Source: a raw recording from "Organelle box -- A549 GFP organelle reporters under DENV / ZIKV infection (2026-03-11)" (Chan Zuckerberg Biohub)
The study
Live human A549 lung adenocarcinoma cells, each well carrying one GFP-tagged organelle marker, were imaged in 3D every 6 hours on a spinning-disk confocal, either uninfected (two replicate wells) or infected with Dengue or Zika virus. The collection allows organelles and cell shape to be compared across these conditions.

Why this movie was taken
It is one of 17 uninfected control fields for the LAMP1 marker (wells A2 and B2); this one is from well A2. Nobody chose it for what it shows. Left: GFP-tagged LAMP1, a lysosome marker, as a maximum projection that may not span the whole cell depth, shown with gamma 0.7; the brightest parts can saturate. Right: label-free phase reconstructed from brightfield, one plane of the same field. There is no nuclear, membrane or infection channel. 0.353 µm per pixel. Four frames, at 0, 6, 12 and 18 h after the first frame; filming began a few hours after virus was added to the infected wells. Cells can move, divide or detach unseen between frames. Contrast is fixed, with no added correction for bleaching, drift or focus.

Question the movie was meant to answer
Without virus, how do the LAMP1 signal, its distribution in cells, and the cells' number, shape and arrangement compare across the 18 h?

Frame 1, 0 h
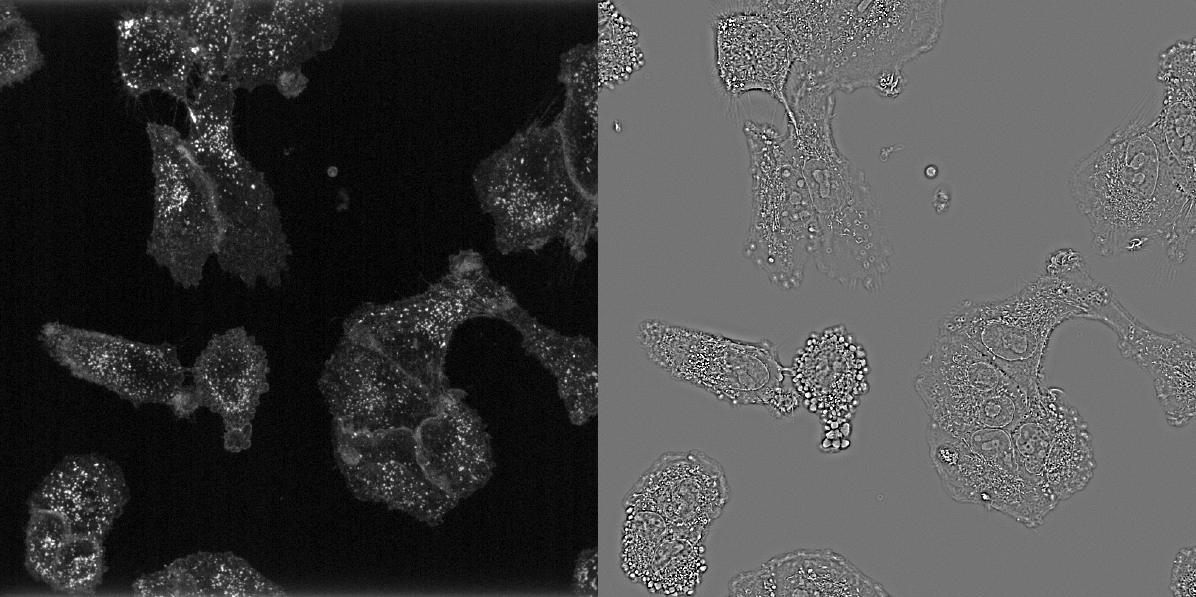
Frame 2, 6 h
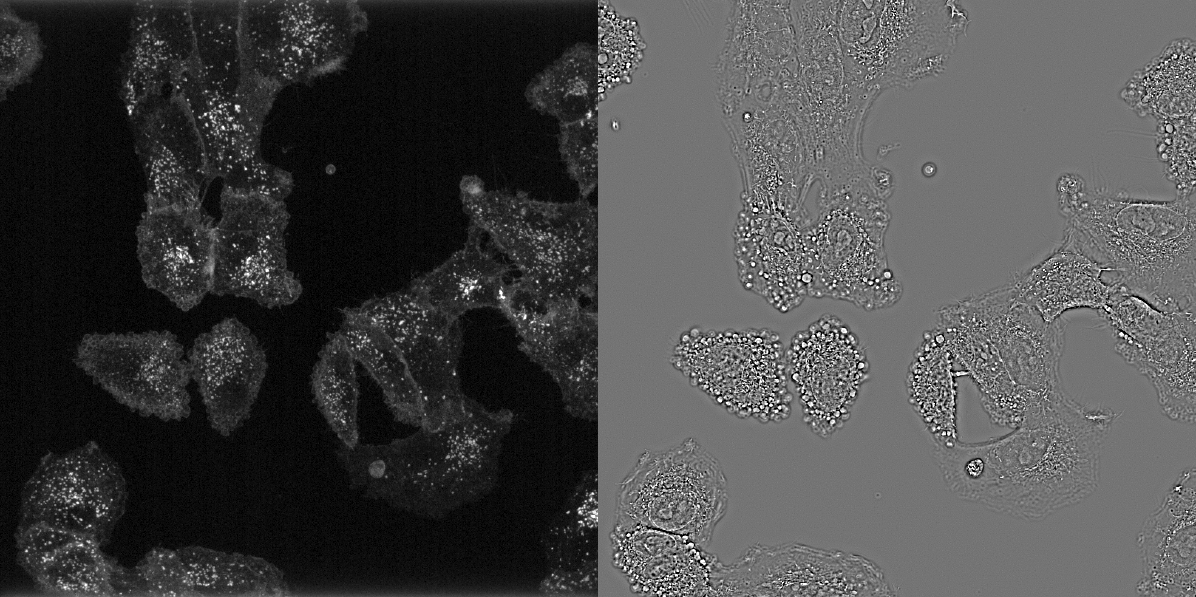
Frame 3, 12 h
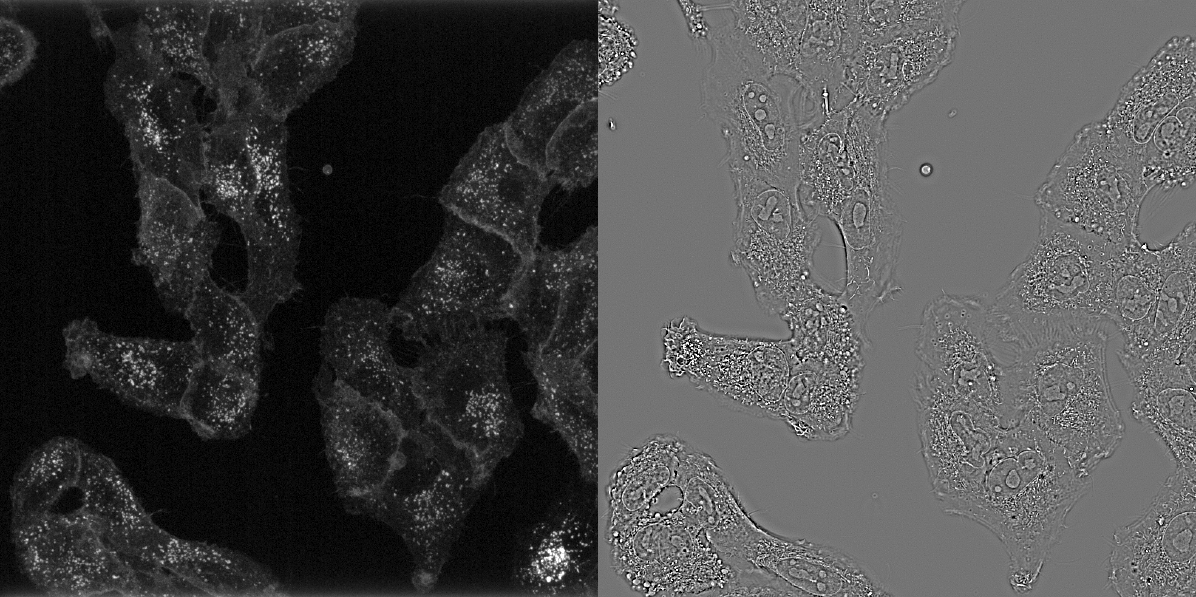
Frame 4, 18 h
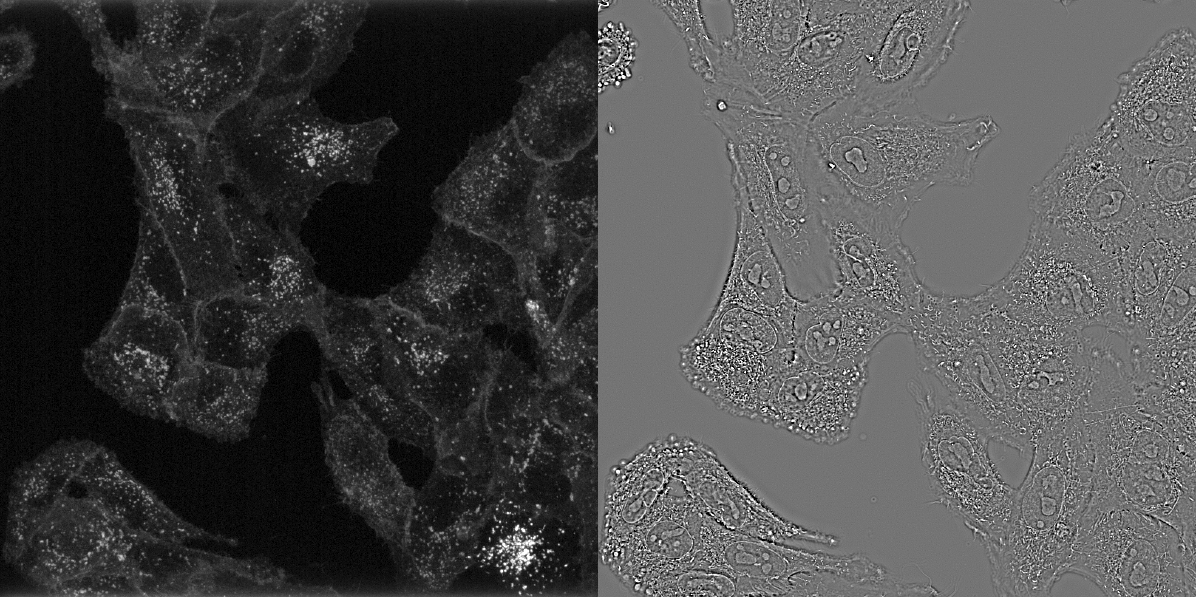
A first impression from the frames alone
A migrating cell may have engulfed a LAMP1-positive extracellular body. Seen: a small round body, LAMP1-positive and dense in phase, rests almost unmoved on bare substrate at 0, 6 and 12 h. At 18 h the protruding cell covers that spot and the free body is gone. The cell's lysosome cluster now holds one unusually large, bright, compact LAMP1 body, a few µm from the old position. Known: cells with epithelial character can engulf apoptotic or membrane debris, and lysosomes then gather at and fuse with the phagosome. Inference: the cell took up the body, and its one-sided lysosome cluster may reflect a phagosome rather than, or as well as, centrosome polarity. The transfer falls in an unseen 6 h gap. The body could instead have been pushed away, lie under or over the cell, or be unrelated to a large endogenous lysosome.

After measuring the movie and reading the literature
Did a crawling cell swallow nearby debris?
A small round piece of cell debris lay still on the dish for 12 hours and was gone 6 hours later, once a lung cancer cell had spread over the spot; that cell then held an unusually large, bright lysosome-type body about 6 µm away, but in this single case nothing shows that the two are the same object.

One event was examined, in one of six movies. The tests that would decide it (imaging inside the 6 h gap, the depth of the 18 h body, a cargo or acidity label) cannot be run on these files. The comparison that could be run does not support a rule: of four free objects later covered by a cell, only this one was followed by a large LAMP1 body nearby, though the others were imperfect matches.

The observation itself holds. Bare ground beside the upper cell island carries a round body, dense in phase and LAMP1-positive, at 0, 6 and 12 h, 3.5-3.7 µm wide. Its small movement largely follows field drift. At 18 h a cell has spread over the spot. A template of the body finds it in the other frames but not there, although the same search recovers the body in 200 of 200 trials when it is added to this cell's 18 h phase image. At quarter contrast it is recovered in only 27%, so a faded or out-of-focus body could be missed.

The covering cell then holds a compact LAMP1 body, 3.0 µm across, 6.4 µm from the old spot. Its score of 157 exceeds the island's earlier maxima of 87-97 and ranks second of 25 candidates in ordinary-expressing cells over 24 frames. Projection pile-up of this cell's ordinary lysosomes rarely reaches it: 0 of 2,000 maximum overlays and 7 of 2,000 summed ones.

Several measurements go against uptake. The body's outline cannot be told from that of an evident lysosome cluster. It is five times brighter per pixel and holds three times the GFP of the free body, so most of its LAMP1 would be the host's; that suits a matured phagosome and an enlarged endogenous lysosome equally. It has no distinctive phase core. About 15% of the cell's lysosome cluster lies as near to the old spot. Another debris object vanished from bare ground, and a scrap 10 µm away could have been cargo instead.

I put uptake of this body at about 40% and loss of the body plus an unrelated lysosomal structure at about 48%. Identity, internalisation and cause are untested. The idea that a phagosome explains the one-sided lysosome cluster is weak: the body sits at the cluster's edge.

The record has no paper. The nearest opened work shows RPE1 cells engulfing apoptotic bodies in 2-5 µm cups that recruit LAMP1 (PMC10356898); A549 cells form LAMP1 vesicles around conidia (PMC8198894). Only the setting would be new.

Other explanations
(1) Debris displaced, detached or carried away, with an unrelated enlarged endogenous lysosome, autolysosome or tight lysosome group: about 48%. For: debris at (343,200) vanished from bare substrate between 0 and 6 h; it may have washed off or joined the lumpy object at the cell edge near (285,180), not tested. The 18 h shape is not separable from a cluster. A smaller bright round body exists in u2_2 f2 with no known debris contact. Against: a score this high is new in the island and rare elsewhere.
(2) Another source: the scrap near (285,151), gone by 12 h, lies 28 px (10 µm) from the 18 h body and could have been cargo instead; about 4%.
(3) Debris still under or over the cell, itself the bright body: about 5%. Against: peak GFP about 5-fold higher and phase ring lost.
(4) Artefact (saturation, drift, misregistration, splice, projection pile-up): about 3%; see checks.
(5) Separate claim, that a phagosome explains the one-sided lysosome cluster: under 10%. The body sits at the cluster's edge, and other cells show clusters beside the nucleus (by eye, not counted).
What the free body is (apoptotic body, bleb, large vesicle, midbody remnant) is unknown.

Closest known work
NEAREST: PMC10356898 (opened, passages). RPE1 cells, non-professional phagocytes, take up apoptotic bodies in 2-5 µm cups; LAMP1 vesicles gather at the cup, and live imaging shows internalised PS-beads becoming LAMP1-positive and losing the pH-sensitive signal. Same: non-professional host, target size, LAMP1 gain. Differs: cell line, Protrudin focus, known cargo, resolved uptake.
PMC8198894 (opened, passages): A549 with LAMP1-NeonGreen; LAMP1 vesicles form around internalised Aspergillus conidia, live. Same: cell line and marker. Differs: fungal cargo.
PMC6695441 (opened, passages): 21 normal cell lines phagocytose; says non-professional phagocytosis by cancer cells has been described for decades. No A549 or LAMP1 data found in the passages.
PMC6639393 (opened, passages): extracellular midbodies internalised and long-lived. Defined cargo; no LAMP1 passage found.
Openings only, not opened: PMC7864402, PMC7448217 (airway epithelial cells ingest apoptotic cells), PMC7994562.
LEFT AS NEW: only the setting, a spontaneous candidate in an untreated A549 LAMP1 culture. No new mechanism.

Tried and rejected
A comparison picture used a swapped coordinate, (304,530) for (530,304); discarded, replaced by a check. A phase-core score first looked extreme (99.9th percentile) because a local maximum was compared with single pixels; compared fairly it is about the 97th percentile in the cluster and the 90th over all cells, so it is not used. Solidity, eccentricity and core variation were tried to tell one body from a group and do not separate them; my earlier wording 'clearest large single-looking body' was by eye and is withdrawn. One comparator in a check (other4 f2) failed to segment and is ignored. Ring against filled disk is not used: a small shell in maximum projection looks filled. The host cell could not be identified surely at 12 h, so 'new' is tested for the island, not the cell. Very high expressors were excluded from the survey.

